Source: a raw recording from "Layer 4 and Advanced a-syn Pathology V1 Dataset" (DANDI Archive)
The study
Alpha-synuclein preformed fibrils, which seed Lewy-like aggregates, were injected into mouse primary visual cortex (V1), and neuronal calcium was imaged there in vivo: layer 4 at 3-6 months, and Thy1-jRGECO1a mice at 11-13 months.

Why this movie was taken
It is one of many runs collected to follow V1 activity at an advanced stage. Live Thy1-jRGECO1a mouse 1222, 13 months after injection; the file does not say whether it received fibrils or was a control. The run is labelled DG, read as drifting gratings; stimulus times are not stored. Two-photon imaging of jRGECO1a, a red calcium indicator in excitatory neurons that brightens when they fire; it does not label aggregates. Left: fluorescence, fixed contrast. Right: same field, dF/F above each pixel's 30th percentile in this clip, 0% (black) to +16% (white); falls below baseline are not shown, fine speckle is noise and embossed edges are motion. The clip covers 59.6 s, raw frames 581-1180 of 1500 at 10 Hz, 4 averaged per frame (0.4 s), rigidly aligned and smoothed in space and time, so brief events are blunted. Bleaching is not corrected. Spatial scale and depth not recorded; orientation may be rotated or mirrored. Not chosen for content; may be uneventful.

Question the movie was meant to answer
Does calcium fluorescence in this V1 field change during the visual stimulation run, and if so where, when and in how much of the field?

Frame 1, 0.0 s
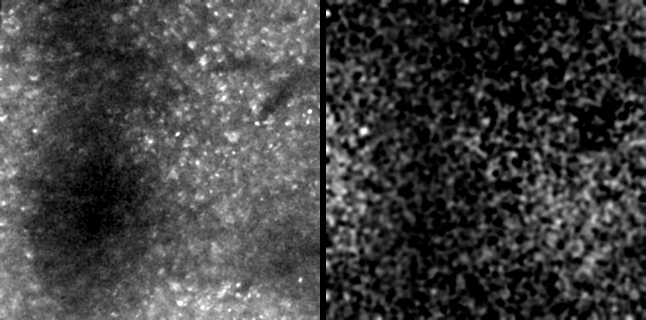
This patch of visual cortex holds excitatory neurons expressing jRGECO1a, packed among their dendrites and axons, the neuropil that gives most of the diffuse fluorescence. When a neuron fires, calcium enters through voltage-gated channels and the indicator brightens within a fraction of a second, then fades over roughly a second as calcium is pumped out. In healthy V1, gratings drive sparse, orientation-tuned subsets of cells. Synuclein aggregates could disturb that through synapse or cell loss, but this mouse's treatment is unknown, so the run can only show how active its circuit is.

The broad dark band is probably the shadow of an overlying surface vessel, and the short dark streak a smaller vessel. The many compact bright puncta look too small for whole somata; they may be indicator trapped in lysosomes, known for jRGECO1a, or age-related lipofuscin, and needn't report firing.

At this moment the network shows no clear cell-by-cell response. Neuropil beside the shadow, at the far edge and on the opposite side, sits weakly and diffusely above baseline, with one brighter spot near the far edge. This could be shared low-level input, but uncorrected bleaching also raises early frames. The faint ring in the close-up could be a soma with a dim nucleus, or noise.

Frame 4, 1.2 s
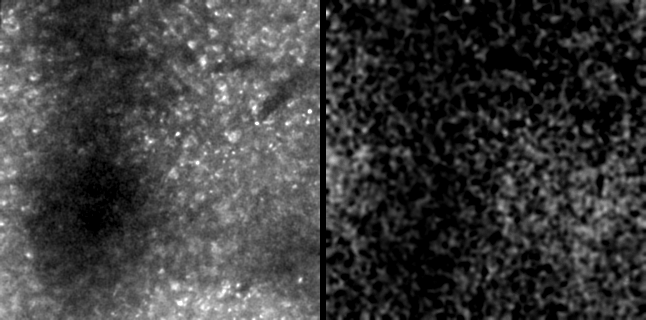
No neuron fires a clear transient over this interval; the neuropil opposite the vessel shadow stays slightly above baseline, while the weaker elevation beyond the shadow fades somewhat. A brief shared burst of firing should have largely decayed within about a second, so a patch that persists this long without sharpening into cells fits either sustained, low-level activity in many dendrites and axons or a slow non-neuronal drift. Bleaching, a small change in focus, or altered light absorption by blood could all produce it, and the patchiness argues against uniform bleaching alone.

The small bright spot near the far edge dims by 0.4 s and is lost by 0.8 s. That is fast enough for calcium clearance from a small process, but its rise was not captured, so noise or motion remains possible. The faint ring does not persist as a distinct structure, so it was probably noise rather than an active soma. The compact bright puncta stay steady, as expected of indicator deposits or lipofuscin.

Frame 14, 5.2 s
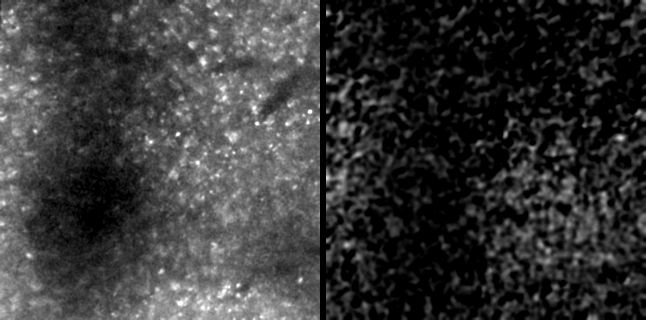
The whole field brightens briefly by about 1%, then settles. The rise starts after 1.2 s, peaks at 2.4 s and is gone by about 3.6 s, on both sides of the vessel shadow and inside it. Bleaching can only dim the indicator, so it cannot produce this. A brief shared input, such as a grating response or a change in arousal, could load calcium into many dendrites and axons at this speed. However, the shadow, where fluorescence is less than half that of the brightest tissue, gains almost as much light as the tissue beside it. Calcium in neuropil at the focus should add light in proportion to its fluorescence, so out-of-focus neuropil or stray light from the stimulus screen may contribute. No soma stands out.

The patch opposite the shadow stays above baseline through 5.2 s, outlasting the brief rise, so a slower source probably underlies it. A compact spot brightens near its far edge at 5.2 s. It could be calcium in a small process, but a bright punctum moving slightly could look the same.

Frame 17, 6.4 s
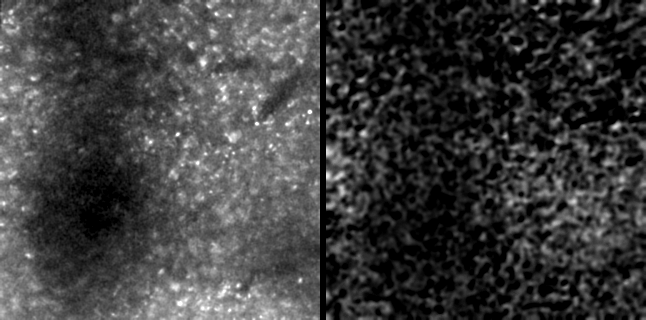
The neuropil brightens weakly again across much of the field, roughly four seconds after the previous rise. It changes little by 5.6 s, then rises through 6.0 and 6.4 s, most clearly in the persistently raised patch opposite the vessel shadow and at the far edge beyond the shadow, with a faint spread into the shadow itself. Shared synaptic input loading calcium into many fine dendrites and axons could do this, and it would be the second such rise in this clip. Two rises are too few to show a rhythm, and stimulus times are missing.

The tissue has also shifted slightly. Around the small vessel, dark and bright edges appear together by 6.4 s, and a bright spot sits beside a fixed punctum, as a small displacement would produce. Fine detail stays as sharp as before while the field brightens, so a loss of focus is an unlikely cause of the neuropil signal. The compact spot seen at 5.2 s is gone by 5.6 s, so it gives little evidence of a firing process. No soma stands out, so individual cells' firing remains unresolved.

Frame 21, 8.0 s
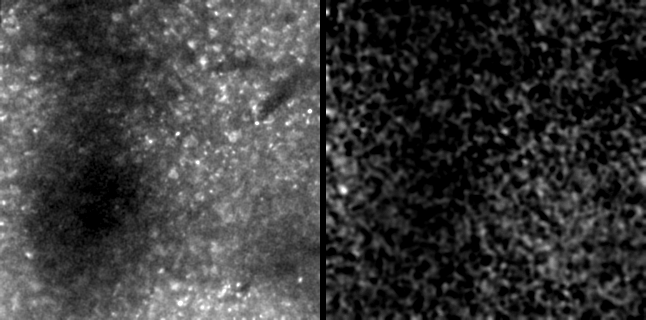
The neuropil holds its weak elevation for about a second and then lets it fade. The field level is flat from 6.4 to 7.6 s and lower by 8.0 s; the patch opposite the vessel shadow is strongest around 6.8 s, and clearly weaker by 8.0 s, though not back to baseline. A decline of this kind would suit calcium being cleared from many dendrites and axons after shared input eases.

The tissue shifts across the small vessel's field between about 7.6 and 8.0 s, by less than the width of a punctum, just as the signal falls. Fine detail keeps its sharpness through the shift, so defocus is an unlikely reason for the dimming, although the displacement itself alters the edges around vessel and puncta.

Within the patch, a small cluster with a bright point is clearest at 7.6 s and almost gone at 8.0 s, too faint and brief to call a firing soma. Compact spots at the field's two side edges at 8.0 s sharpen exactly during the shift, so they are more likely displaced puncta than calcium.

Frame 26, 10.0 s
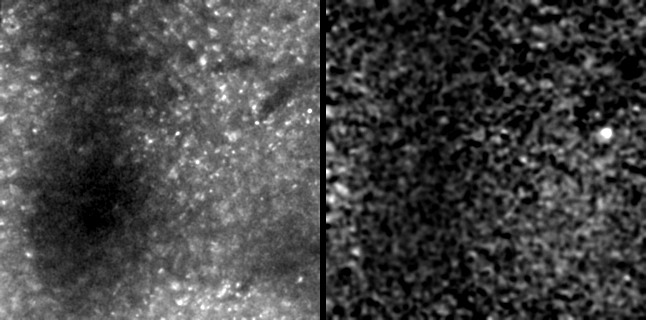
A small, rounded structure just beside the small vessel appears to load with calcium, the clearest local candidate for firing so far. It is at most marginal at 9.2 s, about 10% above its surroundings at 9.6 s and 21% at 10.0 s, and still climbing. Its footprint matches that of cell bodies that flash clearly in another recording of this mouse, if the magnification is the same, so a burst of spikes in one soma is the likelier source; a dendrite cut in cross-section would also be rounded. It coincides with no bright fixed punctum, and the tissue holds its position while it brightens, so displacement is unlikely. Its decay should help decide.

The neuropil dims further on the shadow side by 8.4-8.8 s, then rises across the field, including the shadow, by 9.6-10.0 s. This third rise, again about four seconds after the last, overlaps the local one. Shared input might drive both, but the link is a guess, and the field-wide part again adds almost as much light in the dim shadow as elsewhere.

The edge spots seen at 8.0 s fade within about a second. A spot clearest at 8.4-9.2 s overlies a fixed punctum, so probably reflects movement.

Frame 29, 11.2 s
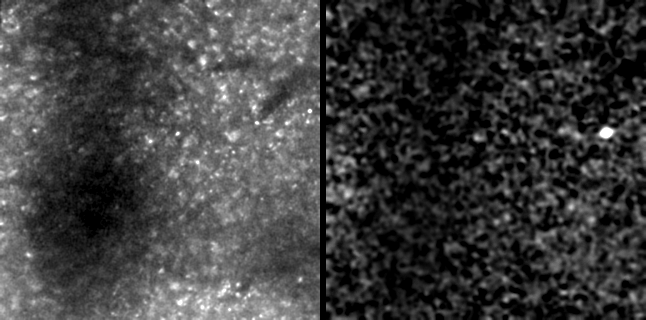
The small structure beside the vessel keeps a high calcium signal while the neuropil around it falls, so its activity is local rather than part of a field-wide rise. It reaches about 31-33% above its surroundings by 10.4-10.8 s, twice what the dF/F scale can show, and is still near 30% at 11.2 s. It is broadest at 10.4 s and narrows and elongates slightly by 10.8 s. Holding such a level for about a second fits a spike burst or repeated firing better than one spike, in a soma or perhaps a dendrite, because half-decay of jRGECO1a in visual cortex is only about 0.1-0.4 s [PMC6181368; PMC4846379].

The third field-wide rise is the strongest so far. It peaks at 10.4 s, then fades by 11.2 s, most clearly in and beyond the vessel shadow. The mismatch in time weakens a common focus shift as the cause of both. Below-baseline patches lie between the structure and the vessel, so local vessel movement could contribute a little, but not readily a rise this large.

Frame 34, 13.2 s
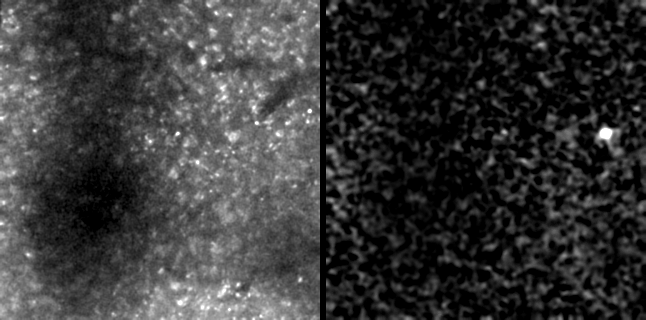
The small structure beside the vessel climbs to its highest calcium level, about 34% above its surroundings at 12.4-12.8 s, and begins to fall by 13.2 s, to about 29%. This is more than three seconds after it first filled. A single spike's jRGECO1a signal should have decayed long before, so repeated firing or prolonged calcium entry fits better, in a soma or dendrite. Slow clearance in an unhealthy cell is possible, but the late climb needs renewed entry. The faint tail at 13.2 s may be an attached neurite or noise.

At the small vessel's outer end something different happens. A dark patch there brightens by about a quarter between 11.6 and 12.8 s, as if the vessel's shadow retreats, and stays filled at 13.2 s. A shift or narrowing of the vessel, or less absorption by its blood, explains that better than neurons firing. It lies apart from the structure, which was already bright before the patch filled in.

The neuropil meanwhile quiets. The patch opposite the shadow is still raised at 11.6-12.0 s but nears the surrounding level by 13.2 s, so the local signal continues without sustained field-wide activity.

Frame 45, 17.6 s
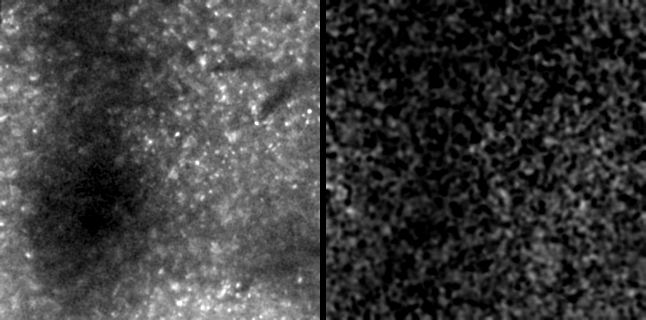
The small structure beside the vessel unloads its calcium in two stages. From its peak it settles near 24% above its surroundings at 13.6-15.2 s, then falls to about 13% at 16.0 s and is indistinguishable from its surroundings by about 17.2 s. The second fall halves in a little under a second, slower than jRGECO1a's half-decay of about 0.1-0.4 s in visual cortex [PMC6181368; PMC4846379]; temporal smoothing accounts for part of that, and firing that tapers off could account for the rest. Several seconds at two levels more likely reflects repeated firing or sustained entry, at a declining rate, than slow clearance. A soma or a dendrite remains plausible. A local focus change is hard to exclude, but the two levels make a single shift unlikely.

The neuropil follows its own course: it lifts briefly at 14.0-14.8 s, peaking at 14.4 s and so keeping the roughly four-second spacing, is low at 15.2 s, and is broadly higher again by 16.8-17.6 s, after the local signal has gone. The two are therefore not simply coupled. The tissue shifts back and forth at 15.6-17.6 s, so spots at the far edge at 17.6 s, which border dark patches, probably reflect movement.

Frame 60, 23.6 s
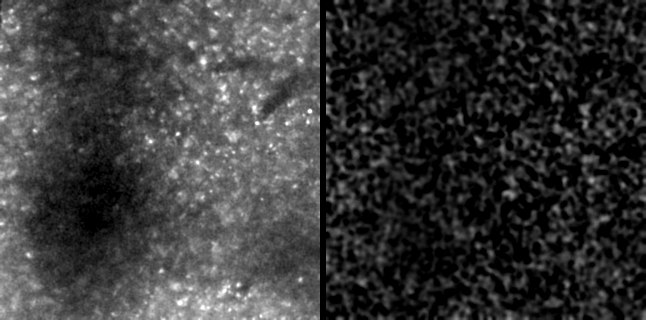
The small structure beside the vessel loads with calcium again, about 9 s after its first episode began, and more weakly. It is near 7% above its surroundings at 18.4 s, peaks near 15% at 19.2 s, sags, lifts again to about 11% at 21.2-21.6 s, and is down to about 4% by 23.2-23.6 s. Return to the same place with the same footprint supports one soma or dendrite that fires repeatedly, perhaps when a preferred grating recurs, but two episodes without stimulus times cannot show that.

The tissue shifts slightly at 18.0-18.8 s, when paired edges appear near the vessel and a distant fixed punctum also brightens. It then holds its new position while the structure dims and brightens once more, so movement alone is a poor explanation; a local focus change remains possible.

The neuropil has its own brief rises, peaking near 18.4 s and, smaller, near 22.4 s, again about four seconds apart. Between them the patch opposite the shadow weakens by 20.8-21.6 s while the structure remains bright. Apart from these shared rises, activity is local and occupies a tiny fraction of the field.

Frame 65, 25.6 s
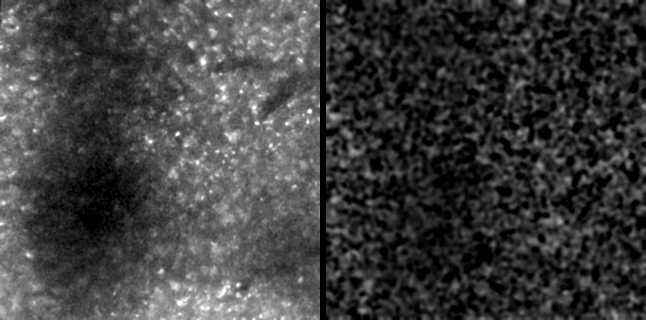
The circuit is close to quiet for most of this interval, then the neuropil starts to brighten weakly again. The small structure beside the vessel shows no third episode, so its calcium entry has stayed low since the second one ended, and with only two episodes no rhythm can be inferred.

Through 24.8 s the neuropil shows little organised elevation. By 25.2 s a faint, soft-edged patch appears on the side opposite the vessel shadow, and by 25.6 s the weak rise is broader there. Shared subthreshold or sparse spiking input to many fine dendrites and axons could do this. Bleaching cannot produce a rise, but a slight focus change could, and the signal is barely above the speckle, so it needs to persist to count.

Two compact spots in that neuropil are clearest at 24.0 s and largely gone by 24.8 s. They could be brief calcium in small processes, but fine striping nearby suggests movement, so they are weak evidence of firing.

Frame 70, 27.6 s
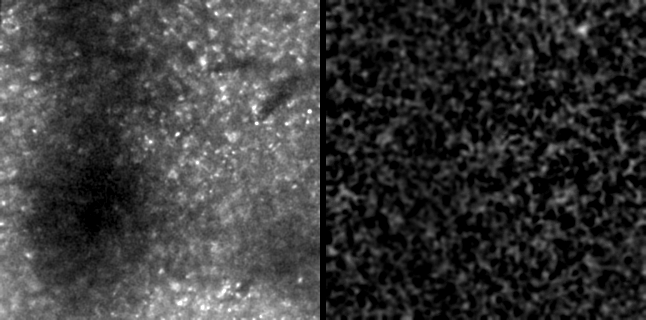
The neuropil's weak brightening now persists and spreads, so the rise that looked marginal at 25.6 s counts as a field-wide change. It is broadest at 26.0-26.4 s, reaching into the vessel shadow, and fades through 26.8-27.6 s, four seconds after the smaller rise near 22.4 s. Shared input loading calcium into many fine processes, followed by clearance, would suit this timing. Even so, the shadow gains almost as much light as the brighter tissue, which suits out-of-focus neuropil or stray screen light as well as calcium at the focus. Fine detail does not soften, so a focus shift is unlikely.

As the neuropil quiets, a compact structure beyond the small vessel, toward the field margin, loads with calcium. It is barely above its surroundings at 26.4 s, clear at 26.8 s, brightest at 27.2 s at about 13%, and near 10% at 27.6 s. Its footprint is as large as the twice-active structure's, so a brief burst in a soma is plausible, and its different time course argues against the field-wide change alone causing it. It is separate from that structure, which shows no third episode. Its decay is not yet resolved, and a local focus shift remains possible.

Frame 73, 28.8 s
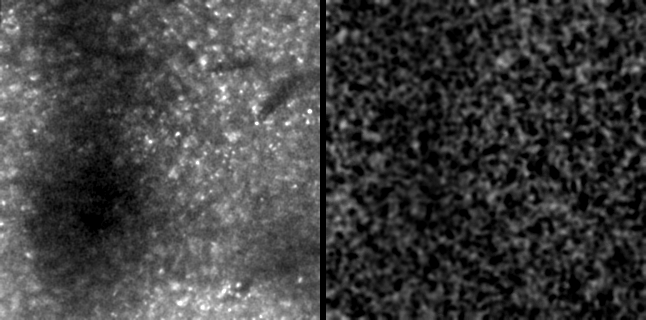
The compact structure near the field margin loses its signal quickly, and the neuropil then begins another weak rise. The structure, brightest at 27.2 s and still near 10% above its surroundings at 27.6 s, is about 5% at 28.0 s and indistinguishable by 28.4 s. A halving in about 0.4 s is what a short burst of spikes should give once calcium entry stops, because jRGECO1a's half-decay in visual cortex is about 0.1-0.4 s [PMC6181368; PMC4846379]. With one short episode it is still weaker evidence than the structure beside the small vessel, which stays quiet, and a passing local focus shift would also end abruptly.

The neuropil is low at 27.6-28.0 s, lifts slightly at 28.4 s and is more widely raised by 28.8 s, mainly opposite the vessel shadow. Renewed shared input to many fine processes could do this, about two and a half seconds after the previous peak. The small vessel's shadow may look slightly more extended as the rise begins, so a blood-volume change remains possible. No other cell body stands out.

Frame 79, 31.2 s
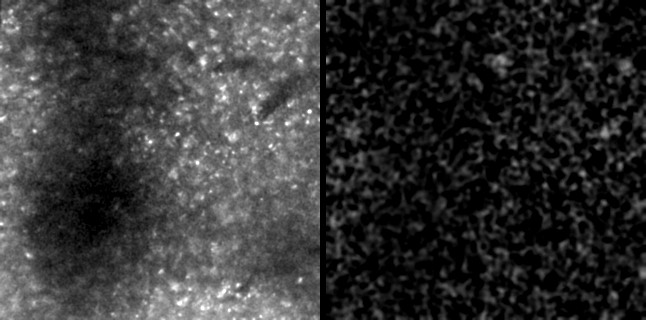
The neuropil completes another weak, field-wide rise and then quiets, while two compact structures keep or gain signal. The elevation spreads into the vessel shadow and peaks at 30.0 s, then drops by about 2.5% of total fluorescence by 31.2 s. Here the brighter tissue gains more light than the shadow, as calcium in shared fine processes should produce. The tissue holds its position and fine detail stays sharp through the fall, so movement or defocus is an unlikely cause.

One structure, between the small vessel and the broad shadow, is faint at 28.8-29.6 s, clear by 30.0 s, strongest at 30.4-30.8 s at about 10% above its surroundings, and slightly weaker at 31.2 s. This gradual build, peaking after the neuropil, suits repeated spikes in a soma or dendrite better than one brief burst.

The twice-active structure beside the small vessel also starts to brighten again, reaching about 8% by 31.2 s at its former site. It lies well apart from the first, so two separate cells or processes are probably active together. A further spot at the vessel's outer end is harder to read, because that patch brightened when the vessel's shadow changed earlier.

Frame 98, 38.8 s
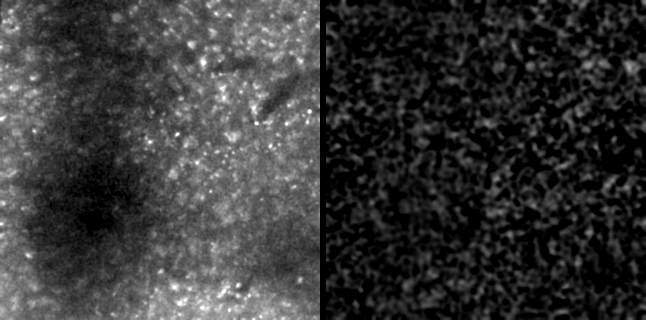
Two cell-sized structures stay active after the field has dimmed. The one beside the small vessel completes a third, weaker episode, reaching about 9% above its surroundings at 32.0 s at the same site, and is near its earlier level by 32.8 s. The one between the small vessel and the broad shadow dips at 31.6-32.0 s, reloads to about 12% at 33.2-33.6 s, halves by 35.2 s and is gone by 36.0 s, with a faint diffuse flicker nearby at 36.8-37.2 s. Raised signal across several seconds suits repeated spikes in a soma or dendrite followed by clearance; a local focus change is not excluded.

The neuropil is mostly low, with a brief small rise at 34.4 s, so this activity largely runs without field-wide support. By 38.8 s it brightens weakly across much of the field, including the shadow, again in step with the four-second spacing.

At the outer end of the small vessel a spot is clear at 37.2-37.6 s and dimmer at 38.8 s. It adds only about 4-5% to a patch that has been brighter since the vessel's shadow retreated there, and a below-baseline patch lies near it. Calcium in a process and a small vessel or focus change therefore explain it about equally well.

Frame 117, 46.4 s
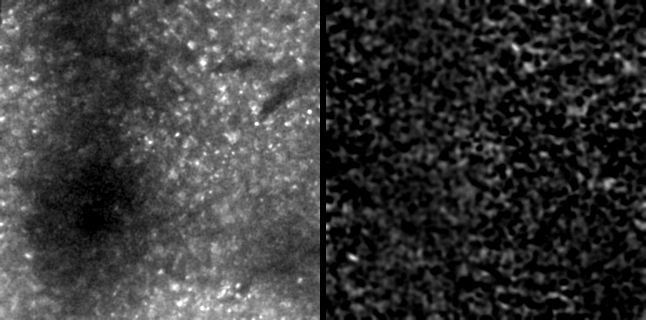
The field brightens strongly once more while the spot at the outer end of the small vessel wavers. The neuropil falls to a low at 41.2 s, then rises by about 2% across nearly the whole field, including the shadow, by 42.4 s and settles by 43.6-44.0 s. Brighter tissue gains clearly more light than the shadow here, so brief shared input that loads calcium into many processes is a good explanation. Another rise, smaller and about four seconds later, peaks at 46.4 s. Striping and brightened fixed puncta accompany it, but they follow a shift of the tissue completed by 45.2-45.6 s. The tissue then stays still while the neuropil brightens, so movement explains the striping better than it explains the rise.

The spot beside the vessel is brightest at 40.0 s, weaker at 41.2 s, clearer at 42.4 s, faint at 44.0 s and visible again at 44.8 and 46.4 s. These changes are only a few percent, on a patch that stays bright since the vessel's shadow changed there. Intermittent firing in a dendrite or soma is possible, but a signal that never returns to its earlier level fits a lasting vessel or focus change at least as well. No cell body is clearly resolved.

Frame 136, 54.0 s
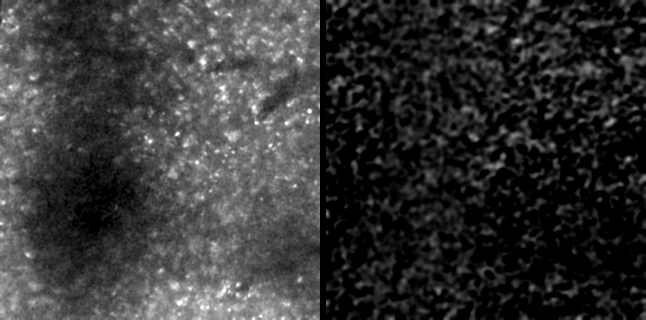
The field-wide rises continue at about four-second spacing, now on a falling background. The rise at 46.4 s fades by 47.2-47.6 s, while the tissue keeps the same position until about 48.4 s. A passing displacement therefore cannot have produced it, and shared input or stimulus-linked light remains. A smaller lift follows at 50.4 s. The tissue shifts at 48.8-49.6 s, which accounts for the striping then, but it is nearly still during the lift itself. The neuropil is low through 51.6-52.8 s.

By 54.0 s it brightens again around the small vessel and into the shadow, but much of the tissue opposite the shadow, away from the vessel, stays near or below baseline. The dim shadow gains almost as much light as the bright tissue, so the uneven picture comes mainly from a slow loss of signal in the tissue opposite the shadow, as bleaching or drift would cause, rather than from input reaching only part of the field.

The spot at the vessel's outer end is most compact and bright at 48.4-48.8 s and weaker by 50.0 s, a change of only about 3%. A below-baseline patch beside it keeps a vessel or focus change as likely as a short burst. No cell body is clearly resolved.

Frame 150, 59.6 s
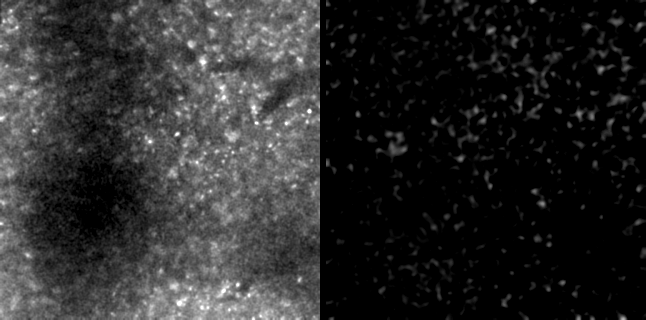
One cell-sized structure inside the broad vessel shadow loads with calcium while the field dims. It is about 3% above its surroundings at 56.0 s, near 11% at 56.8 s, slightly lower at 57.6 s, strongest at 58.8 s at about 14%, and weaker at 59.6 s. Two peaks over about three seconds suit repeated spikes in a soma or dendrite. Dim baseline fluorescence there inflates noise, and a focus change remains possible.

The last clear shared rise peaks at 54.4 s. The field then loses about 4% by 59.2 s, its fastest sustained fall, apart from a brief halt near 58.0-58.4 s. Clearance of calcium explains only the start of this, because the level drops well below that before the rise. Fine contrast, much of it from the puncta, weakens too and bleaching does not accelerate, so focus drift or more absorption by blood is likely.

Across the clip, shared rises recur about every four seconds, between a few tenths of a percent and 1.7%, besides slow drift and a few local episodes. Such regularity points to the stimulation programme, but whether neurons or leaked screen light follow it is not settled, because several rises add almost as much light in the shadow as in bright tissue.

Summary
In V1, excitatory neurons load calcium when they fire, brightening jRGECO1a; shared input can raise the signal across many dendrites and axons. Here the whole field brightened weakly about every four seconds, near 2.4, 6.8, 10.4, 14.4, 18.4, 22.4, 26.4, 30.0, 34.4, 38.8, 42.4, 46.4, 50.4 and 54.4 s, by a few tenths of a percent to 1.7%, usually fading within one to two seconds. A few compact structures followed their own courses. One beside the small vessel rose to about 34% above its surroundings, stayed high at 10-15 s, was gone by about 17 s, and was active again at about 18-23 s and weakly at 30-32.4 s. Others appeared near the field margin (26.8-28 s), between vessel and shadow (about 29-35 s) and inside the broad shadow (about 56-59.6 s). Their footprints match cell bodies seen in another recording of this mouse, if magnification is equal, so somata are likely. The spot at the vessel's outer end is doubtful: that patch brightened lastingly near 12 s, as the vessel's shadow changed. Fluorescence fell slowly overall and faster after 54.4 s, so bleaching, focus or blood absorption also contributes.

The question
Mostly answered for where and when; the source is only partly settled. Fluorescence changes in the whole field, in step with a four-second cycle, and locally in a tiny fraction of it, strongest beside the small vessel at 10-15 s. The same period occurs in all five gratings runs compared; in three, including both from this mouse, it peaks within about 0.3 s at the same point of the cycle counted from the recording's start. It is absent from this mouse's spontaneous run. That ties the rises to the stimulation programme. Visual neuropil responses are known in V1 [PMC5519560], but on average these rises add almost as much light in the dim shadow as in bright tissue, so stray screen light or out-of-focus fluorescence may contribute; those at 30.0 and 42.4 s look more like calcium. Tissue shifts and lost sharpness do not follow the cycle. The local episodes cannot be tied to a grating without stimulus times. Unknown treatment prevents any conclusion about synuclein pathology.

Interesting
1. The four-second rhythm could be a response to each stimulus or light from the screen. That it is stimulus-linked is fairly certain; that it is neuronal is open. Test with a shuttered laser during the same stimuli, a closed eye, and recovered stimulus times.

2. The structure beside the small vessel stayed bright for about five seconds at two levels, then was active twice more, more weakly. It could be a strongly tuned neuron or an abnormally excitable one; after striatal fibril injection, layer 2/3 neurons of somatosensory cortex were hyperactive [PMC8643497]. The signal is certain, firing likely, hyperexcitability a guess. Test with repeated orientations, a calcium-independent marker and known controls.

3. Many compact bright puncta stayed fixed. jRGECO1a is known to accumulate in lysosomes [PMC4846379; PMC6181368]; lipofuscin is an alternative at this age. Their stability is clear, their identity uncertain. Test with emission spectra in unlabelled littermates, and lysosomal and phospho-synuclein staining of the same tissue.

